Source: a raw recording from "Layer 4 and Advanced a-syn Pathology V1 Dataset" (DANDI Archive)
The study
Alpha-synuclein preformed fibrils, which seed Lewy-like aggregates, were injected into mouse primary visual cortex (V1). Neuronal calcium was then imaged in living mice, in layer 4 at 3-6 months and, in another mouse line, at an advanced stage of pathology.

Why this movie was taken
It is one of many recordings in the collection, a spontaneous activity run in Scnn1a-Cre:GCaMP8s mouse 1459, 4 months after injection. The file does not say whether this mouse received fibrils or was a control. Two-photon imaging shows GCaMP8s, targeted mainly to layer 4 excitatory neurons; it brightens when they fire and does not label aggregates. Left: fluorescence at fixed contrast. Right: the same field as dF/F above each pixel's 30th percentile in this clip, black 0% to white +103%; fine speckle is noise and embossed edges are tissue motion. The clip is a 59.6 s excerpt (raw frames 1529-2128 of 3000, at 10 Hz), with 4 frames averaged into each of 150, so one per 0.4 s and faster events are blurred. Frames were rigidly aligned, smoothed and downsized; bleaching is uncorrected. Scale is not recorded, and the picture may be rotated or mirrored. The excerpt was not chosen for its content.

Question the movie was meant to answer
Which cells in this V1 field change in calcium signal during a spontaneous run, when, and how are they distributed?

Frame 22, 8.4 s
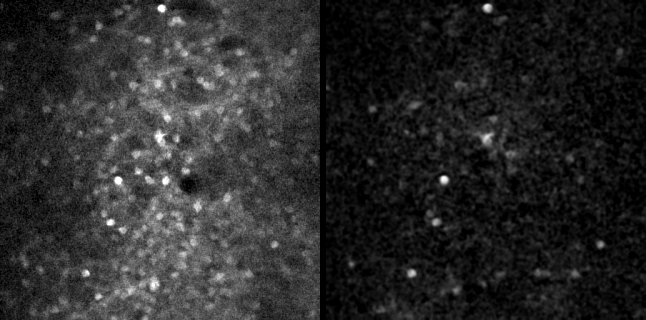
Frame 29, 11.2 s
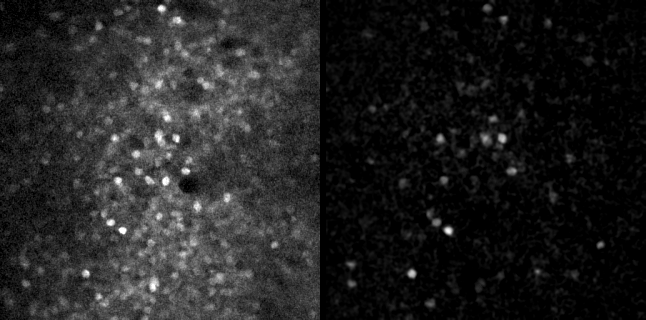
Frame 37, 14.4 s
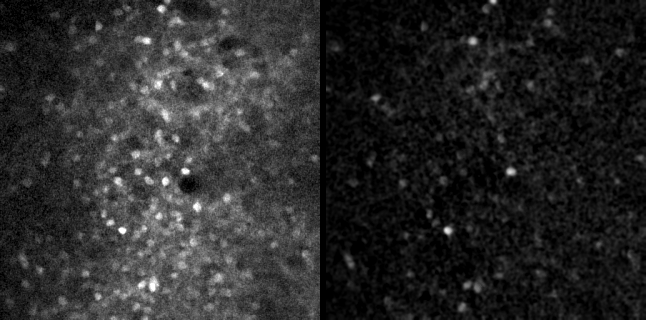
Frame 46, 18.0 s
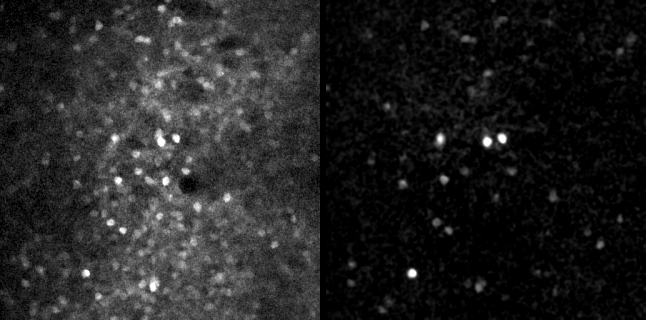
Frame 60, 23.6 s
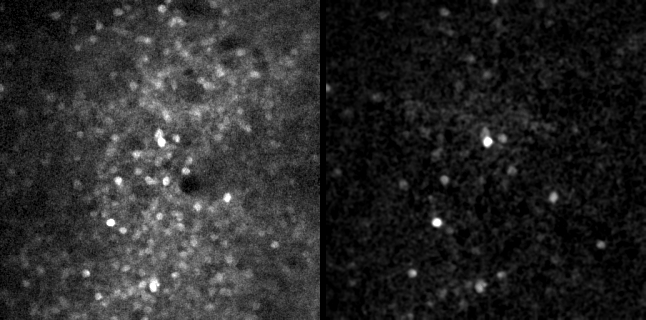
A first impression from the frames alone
A spatially split four-cell subset repeatedly starts together, then its members decay independently. Seen: all four are strongly raised at 18.0 s after being near baseline at 16.8 s, while somata between them do not surge. By 20.4-23.6 s they have separated, and one close neighbour intensifies as its partner fades. The notes record co-activation of the same four near 9 s, a shared bump in two of them at 24.4 s, and a correlation above time-shifted shuffles. Inference: common input or selective recurrent coupling may set onset while each cell's own drive sets duration. No strong four-cell event appears on the sheets after about 29 s, so the subset may depend on cortical state or be short-lived. The set was picked from one event, so its apparent strength is inflated.

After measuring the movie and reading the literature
Four scattered neurons fire together only once
In one minute of recording, four scattered cells in mouse visual cortex switched on together once (at about 17 s), and the supposed earlier repeat was not the same four starting together, because one spot holds overlapping sources and another cell was already on.

Tests that could not be run come first: the remaining 2400 raw frames, the 10 Hz onset order, and the same cells in other sessions were not available. One that could be run came out against a stable group: outside 16-32 s the four are not significantly more correlated than sets matched for activity and spacing (p=0.105).

What is seen is a single clear event. At 17.2 s four cells, two adjacent, one level with them and one distant, rise by 0.60-1.02 dF/F, while the next of 221 regions rises 0.21. The field barely moves and bystanders stay flat, so motion is unlikely. Whether the coincidence beats chance depends on the definition of an onset: p is about 0.01 for large steps, 0.09 for moderate ones and 0.79 for small ones.

The repeat near 9 s is not the same four starting together. The distant cell was on from 5.6 s, the right-hand neighbour lagged, and two outsiders rose as much as some members. At the third spot the light sits 2.9 px from its 17 s position, against 0.7-0.8 px for two control cells, and equal artificial clipping does not remove this. A second source overlapping the lower soma is the simplest reading; which cell it is remains inferred. All four therefore start together in 1 of 2 events.

The later divergence is partly right. Three cells fade with half-times of 2.4, 2.8 and 4.4 s. The fourth does not intensify or decay slowly as far as can be measured: its unclipped pixels show two bouts of equal height, at about 18 and 24 s, with a fall to near baseline between. Its plateau in the picture is largely display clipping.

Cause and mechanism are untested. Shared input or a brief network event is my preferred account (about 55%), with chance plus selection next (30%). Evidence for a field-wide trigger is poor: 10 of 12 background rises came with no such onset. After 32 s no reliable excess remains, although some less strict nulls gave p down to 0.04. The early 0-16 s correlation is high (matched p=0.005), but includes the event already noticed and the merged spot. Fibril effects cannot be judged, since treatment is unknown.

No source paper was found. Transient and stable spontaneous ensembles are established in V1 layer 2/3 (PMC8376248), and false transients from overlapping cells are documented (PMC8815790). What is left is one more example, in one mouse, of known behaviour.

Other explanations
1. Chance overlap of active cells plus post-hoc choice: ~30%. For: threshold dependence; two events in one minute; held-out test against sets matched for activity and spacing gives p=0.105 (observed 0.59, null 95% 0.68). Against: p 0.0015-0.018 at thresholds 0.5-0.6 with weights 0 to 0.8; 0.60 versus 0.21 gap in response.
2. Stable selectively coupled ensemble: ~12%. For: 0-16 s matched-set p=0.005; unmatched p 0.009-0.018 outside the event. Against: matched-set p=0.105 outside 16-32 s and 0.17 after 32 s; D out of step, outsiders included, solo firing. The 0-16 s result uses merged site C and the already noticed event.
3. Motion, focus, lighting or optical crosstalk as the source of the 17 s event: ~3%. Against: shifts <=0.5 px, stable A, B and D footprints. Overlap does explain most of C's apparent part at 8-12 s and possibly A's at 31 s (footprint r=0.48).
4. Fibril effect: untestable, treatment unknown.

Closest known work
Nearest opened: PMC8376248 (passages), spontaneous ensembles in awake mouse V1 layer 2/3, tested against circular shuffles, some stable, some transient, with membership turnover. Same: small co-active sets with changing members. Differs: layer, far longer recordings, no fibril study. Left as new: only one example in a layer 4-targeted line, too short to extend it.
PMC8643497 (passages opened): striatal fibrils, layer 2/3 somatosensory cortex; pair correlations raised during whisking, not at rest. Differs in area, layer and measure.
PMC8815790 (passages opened): overlapping neighbours give false transients whose spatial profile does not match the cell; same hazard as at site C.
PMC11785254 (not opened): cortical dysfunction after alpha-synuclein seeds.
PMC4338011 (not opened): anaesthesia raises spontaneous pair correlations in mouse V1.

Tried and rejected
Two-Gaussian unmixing of site C: centres poorly placed, split one source between both; replaced by NMF and position tests. NMF is not unique, so the conclusion rests on the displacement. A repeated onset order (C, A, B, D) seen in a check was dropped: site C differs between events, D was already on, frames last 0.4 s. C's 10.4 s half-decay was dropped as a clipping effect after a check. My first view that field-wide rises support a common trigger was weakened by the count of 10 of 12 without an onset. Matching to other movies of this mouse failed (a check was a script error).

